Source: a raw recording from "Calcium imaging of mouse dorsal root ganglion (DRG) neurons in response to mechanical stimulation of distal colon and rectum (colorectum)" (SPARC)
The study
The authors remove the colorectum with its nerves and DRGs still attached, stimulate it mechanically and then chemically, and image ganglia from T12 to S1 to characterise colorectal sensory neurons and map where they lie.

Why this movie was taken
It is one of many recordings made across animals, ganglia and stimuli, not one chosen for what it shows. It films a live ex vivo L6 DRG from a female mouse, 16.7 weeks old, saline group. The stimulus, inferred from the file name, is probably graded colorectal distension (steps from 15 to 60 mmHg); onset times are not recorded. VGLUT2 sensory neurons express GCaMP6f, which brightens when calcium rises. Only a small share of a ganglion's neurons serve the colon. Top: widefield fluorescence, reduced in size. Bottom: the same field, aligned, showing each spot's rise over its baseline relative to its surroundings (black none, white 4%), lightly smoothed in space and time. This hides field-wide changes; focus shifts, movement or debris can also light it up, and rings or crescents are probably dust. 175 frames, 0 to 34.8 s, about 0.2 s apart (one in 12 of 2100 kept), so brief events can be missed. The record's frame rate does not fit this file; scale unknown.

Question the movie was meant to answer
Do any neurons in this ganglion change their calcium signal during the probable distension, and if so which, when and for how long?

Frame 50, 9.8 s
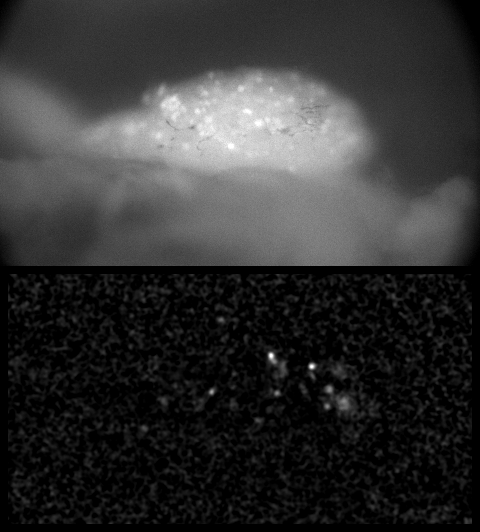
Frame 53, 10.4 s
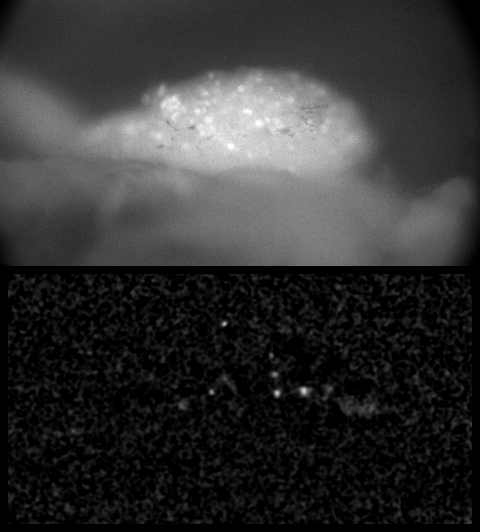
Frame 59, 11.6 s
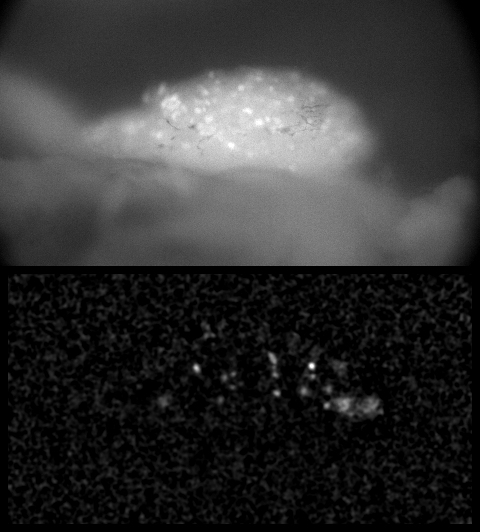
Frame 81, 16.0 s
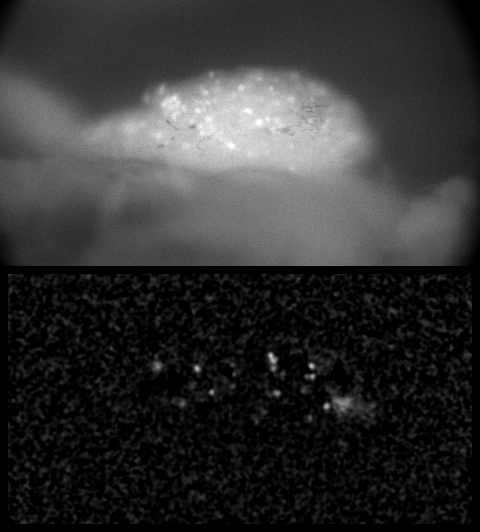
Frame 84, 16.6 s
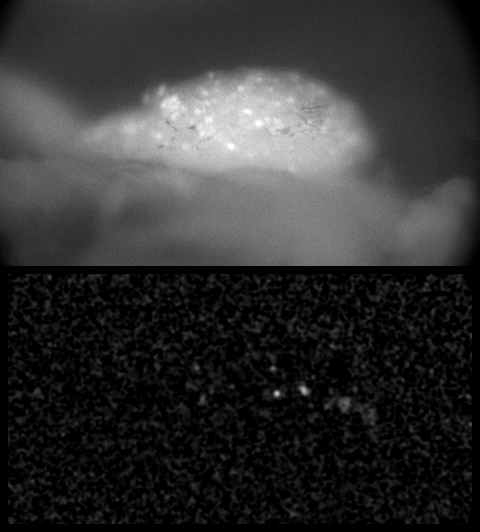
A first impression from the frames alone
One neuron is active in the gaps and falls during stretch, but only once distension has begun. Seen: the soma is quiet at rest before step 1. It brightens to about 4-6% after each of the first three releases, holds through the still gaps, and falls when the next step starts. After step 4 it rises only weakly. Position alone does not explain this, because the tissue lay at the same rest position, dark, at the start. Established: colorectal afferents are usually described as excited by stretch. Inference: this could be an off-responder, a mucosal ending driven by fluid draining or the wall folding back, or an afferent with ongoing firing that stretch reduces. The need for an earlier step suggests the first distension switches it on. The weak fourth response suggests fatigue or that the next step helps reveal it. The nearby dark edge and a focus change remain real alternatives.

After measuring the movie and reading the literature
Neuron active on bowel emptying also senses flow
One nerve cell lights up after the stretched bowel is let go rather than while it is stretched, and the same cell also lights up when fluid runs along the bowel lining, so draining fluid may be what excites it, although other flow-sensitive cells did not do this.

The first reader saw a neuron that is active between distensions rather than during them. That is correct for one cell out of 69 active spots. It is dark at rest and in the first step, gains about 6% over its surroundings after each of the first three releases, falls to about 2% when the bowel is filled again, and reaches only 3.5% after the fourth release. Stretch-driven cells beside it do the opposite.

Movement does not make it. The tissue sits within about 0.15 px of the same place at the dark start, in the bright gaps and at the weak end. Shifting or blurring the resting image gives at most 2%, or the wrong sign. Nor does the display: the traces come from the upper panel, registered afresh.

What the first reader could not see is the companion recording at the same focal plane, where fluid runs along the lining. There the same soma, matched within half a pixel, is silent until flow starts, rises by about 5.5%, and declines slowly. That it responds to flow is seen, in one recording. The step from there is inference: releasing pressure drains the bowel and drags fluid over the mucosa. This would make the need for a first distension trivial, and inhibition by stretch unnecessary.

The evidence against this is real. Outflow was not measured. Filling gives no clear response, and the release after the strongest step is the weakest. Most important, of 17 spots that rise at flow onset in two focal planes, 16 lack the gap pattern, including one with a 10% flow response and no response to steps or gaps. Drainage is therefore not a general stimulus for flow-sensitive cells; it could still reach endings at one place in the bowel. Unloading or collapse of the wall, and firing that stretch suppresses, remain possible. The overlap of the two responses in one cell has about a one in ten chance of coincidence. I put drainage at about one half.

The other distension movies contain no gap-only cell (0 of 97 and 0 of 71), but they are at other focal planes and cannot test this soma.

The group's papers define mucosal afferents as unresponsive to distension and responsive to shear (PMC7991386; PMC6513768), and a review describes them as silent at rest and excited by light stroking (PMC6288476). Activity on emptying was not found in the passages read or the searches. What is left as new is one cell. Logging outflow while comparing fast, slow and sealed emptying would decide between drainage and unloading.

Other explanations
1. Unloading, wall folding or mucosal contact on collapse excites the cell, which also feels flow (about 25%). For: locked to release; other flow-sensitive spots do not fire in gaps. Against: weak fourth response.
2. Ongoing firing switched on by the first step and suppressed by stretch (about 13%). For: residual +2-2.5% in later steps and at the end; neighbour (277,127) fires irregularly after step 1. Against: no full return after step 4 although stretch is absent.
3. Valve-driven flush in the gaps, with none after the last step (about 7%). For: fits the weak fourth response. Against: would also be expected to drive other flow-sensitive spots; the valve schedule was not seen.
4. Motion, focus or the dark mesh edge (about 2%). Against: same position dark and bright; simulations too small or of the wrong sign; same compact spot in shear with only 0.2 px of movement.
5. Blurred light from a deeper cell (about 3%). lyr1_3 has active spots 2-3 px away, but with different time courses.

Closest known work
Nearest: PMC7991386 (opened), same preparation and stimuli; defines shear-responsive, distension-unresponsive mucosal neurons. What is left as new: one such cell whose activity rises in the gaps after distension.
PMC6513768 (opened in passages): same group, 791 lumbosacral afferents, 29% of L6 mucosal; shear called equivalent to fine mucosal stroking. No release firing in passages read.
PMC6288476 (opened in passages): review; mucosal afferents generally silent at rest with brief bursts to light stroking or compression. No emptying response in passages read; this cell's long flow response is not a brief burst.
PMC3791392 (opening only, not opened): stretch-activated firing in mouse colon.
Searches on off-responses, deflation and stretch-inhibited afferents gave no direct match in titles and openings.

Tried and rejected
Position artefact: rejected by matched positions and shift simulation. Blur simulation: wrong sign. ROI size: no effect on the pattern.
Processing: the lower panel's baseline and neighbourhood subtraction could create false rises, so the trace was re-measured from the upper panel with our own registration; raw soma brightness rises too (184.6 to about 196). Keeping one frame in 12 gives 0.2 s sampling, which could hide brief spikes but is unlikely to make three plateaus of about 1-1.5 s. Reduced size could merge neighbouring cells. No repeats among 29 frame pairs; saturation 0.02%.
Population of gap-only cells: rejected. All flow-sensitive cells firing on drainage: rejected, 1 of 17. Same cell in lyr1: not secure. Neighbour (277,127) as a second off cell: rejected.
Positive control: the same measurement finds stretch-driven (271,89), +4.8 to +9.4% in steps.

